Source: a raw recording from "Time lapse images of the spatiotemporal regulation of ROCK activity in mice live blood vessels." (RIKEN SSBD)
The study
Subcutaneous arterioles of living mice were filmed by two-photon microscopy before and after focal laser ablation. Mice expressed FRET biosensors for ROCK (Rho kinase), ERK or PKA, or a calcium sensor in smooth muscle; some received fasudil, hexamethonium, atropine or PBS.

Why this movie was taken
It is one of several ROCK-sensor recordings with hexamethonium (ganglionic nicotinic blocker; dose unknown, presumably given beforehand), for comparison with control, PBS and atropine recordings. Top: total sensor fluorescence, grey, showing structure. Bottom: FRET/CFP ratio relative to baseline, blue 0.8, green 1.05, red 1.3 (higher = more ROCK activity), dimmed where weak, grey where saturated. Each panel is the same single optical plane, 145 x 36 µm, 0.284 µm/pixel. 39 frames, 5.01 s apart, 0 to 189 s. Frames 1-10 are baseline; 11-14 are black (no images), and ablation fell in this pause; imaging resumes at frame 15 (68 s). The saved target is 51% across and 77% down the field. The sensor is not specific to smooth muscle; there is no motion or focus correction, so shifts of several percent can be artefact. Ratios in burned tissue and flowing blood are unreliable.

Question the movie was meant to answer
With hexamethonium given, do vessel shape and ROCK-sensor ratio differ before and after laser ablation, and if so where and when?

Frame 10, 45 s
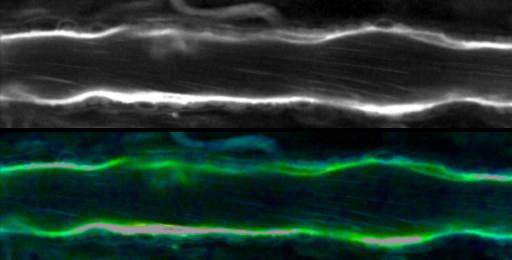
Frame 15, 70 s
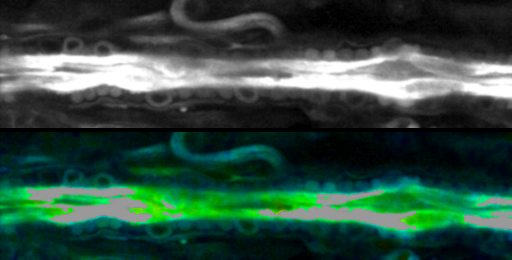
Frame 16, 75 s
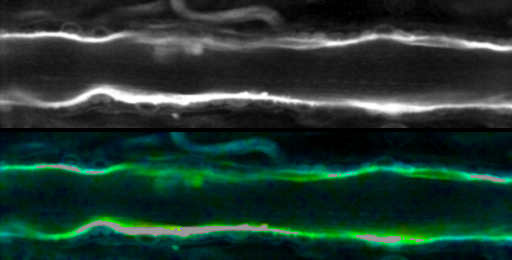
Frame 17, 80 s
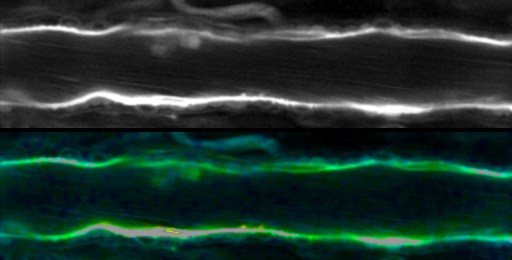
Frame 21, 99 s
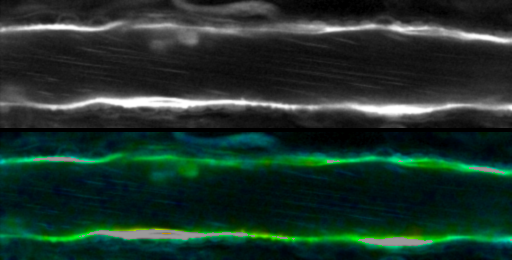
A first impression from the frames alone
Contracted-looking outer cells show no ROCK ratio rise at the narrowest moment. Seen: the outer profiles are round and prominent at 70 s and are neither saturated nor lost, yet their ratio stays near or slightly below baseline, as before injury. Known: ROCK supports sustained tone by inhibiting myosin phosphatase, while calcium can start contraction by itself. Inference: the narrowing may be a calcium-driven or passive event that ends before ROCK is engaged, which would also fit the lack of sustained tone afterwards. The sensor may be too slow or too dim in these cells to show a brief rise.

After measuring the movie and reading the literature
Narrowed artery shows no early Rho-kinase rise
In the one frame showing a small mouse artery at about half its width after a laser injury, ten plump cells around it, taken together, showed no rise in a Rho-kinase sensor; whether calcium, lost blood pressure or unchanged background Rho-kinase activity explains the narrowing was not tested.

Missing tests first: calcium, fasudil, pressure and imaging through the shot were not available, so the cause of the narrowing is untested.

What is seen. When imaging resumed, the arteriole was at about half its earlier width (about 9 against 18 µm) and back to 18 µm one frame later. Round and ring-shaped profiles along both faces were plump in frame 15 and flatter before injury. They look like circumferential smooth muscle cells cut across; that identity is inferred.

Ten matched profiles averaged -0.017 (SEM 0.006) at frame 15, and no trial of 200 with shifted regions gave a mean rise. Six of ten fell, two were flat and two rose by 0.012 and 0.017. Coil and lower tissue were unchanged. A simulated 5% cell rise gave +0.023, so a mean rise of that size would have shown; about 3% or less, or a 3-5% rise in single cells, could be hidden. The fall itself may be reduced overlap with the brighter inner layer.

Measurements against the reading: the unsaturated inner wall rose to 1.021 from 1.002-1.009, in a much larger pixel set. In the PBS movie the outer layer near the lesion rose from about 1.00 to 1.027 in the first frame and 1.050 by 10 s; intensity matching leaves a first-frame rise in dimmer pixels and none in brighter ones, with both up by frame 17. So absence of an early rise is not general. In favour, the far PBS layer narrowed with little or no change (0.973-0.987 against 0.959-0.973), and one ring cell in another hexamethonium movie showed no first-frame rise (0.958); its later rise accompanies a larger tissue rise. Drug effects cannot be assigned from these counts.

Interpretation. Isolated rat artery contracts first through calcium and then holds tone through RhoA/ROCK (PMC11959149); brief depolarisation constricts mouse brain arterioles for less than 30 s. A calcium-started event fits, but so do lost distending pressure, sufficient basal ROCK activity, and a slow or diluted sensor. Smoothing and the unimaged pause could also hide a small or finished response.

The source paper was not found. What remains new is one in vivo frame after laser injury. This is a sound average negative in one movie, of low to moderate interest.

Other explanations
1. Passive narrowing from loss of distending pressure, about 0.2. For: reopened within 5 s; few streaks in frame 16 by eye. Against: frame-16 lumen texture (SD 3.93) lies within later flowing frames (3.0-4.2), so a flow stop is not shown. Plump cells do not discriminate.

2. Sensor too slow, weak or diluted, about 0.2. For: 3% or less could be hidden; ROCK/RhoA reporters respond over minutes in fibroblasts (PMC11548655). Against: the near PBS layer rose by 0.03-0.05 within about 10 s, although geometry may contribute there too.

3. Overlap artefact masking a small rise, about 0.1. Thicker cells overlap less with the higher-ratio inner layer, which lowers their reading. For: upper cells fell, lower cells did not; inner wall is about 1.00-1.02. Against: a 5% mean rise would need an opposite error of about 0.04.

4. Real small fall in ROCK activity, about 0.05. For: -0.017, SEM 0.006. Against: rival 3 explains the size; lower cells show only -0.004.

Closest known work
Nearest, opened: PMC11959149. K+-evoked contraction of rat caudal artery: phasic part calcium/MLCK, tonic part RhoA/ROCK. Same: contraction can precede ROCK engagement. Differs: isolated strips, minutes, K+, no injury; Rhosin also reduced the phasic part. Left as new: only the in vivo, outer-cell setting after laser injury, in one frame.

PMC9481242 (opened): optogenetic constriction of mouse brain arterioles, relaxing within 30 s. Differs: no ROCK sensor, no injury.

PMC11548655 (opened): ROCK reporter, calcium-dependent activation over minutes in fibroblasts. Differs: cell type, sensor.

PMC6777979 (abstract only): arteries lacking G12/G13 or ARHGEF12 lose myogenic vasoconstriction and RhoA activation despite normal calcium; argues that calcium alone may not suffice.

PMC7383902 (opened): FRET intravital review; no arteriole ROCK data in the passages found.

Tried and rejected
The negative shift as a real ROCK fall: not accepted; overlap changes when cells thicken, and lower cells barely fall. The late rise as delayed ROCK activation: rejected; the coil rises as much or more. Lumen texture as a flow-stop test: inconclusive. Atropine outer boxes: rejected, not cell-tracked and tissue drifts. The PBS near-lesion first-frame rise as a clean positive control: weakened by intensity matching. My earlier statement that outer cells could not be separated in hexamethonium 8f was wrong: one ring cell could be measured; automatic tracking mislocated it in baseline frames 7-10, so hand ROIs are used there. Fasudil and calcium movies were unavailable.

Processing: the panels are smoothed and shown as one plane without motion correction. Smoothing mixes bright inner-layer light into these cells and could hide a rise of about 3% or less; no projection is involved. Excerpting matters: the black pause hides the laser shot and the onset of narrowing, so an earlier ROCK change that had ended is not excluded.

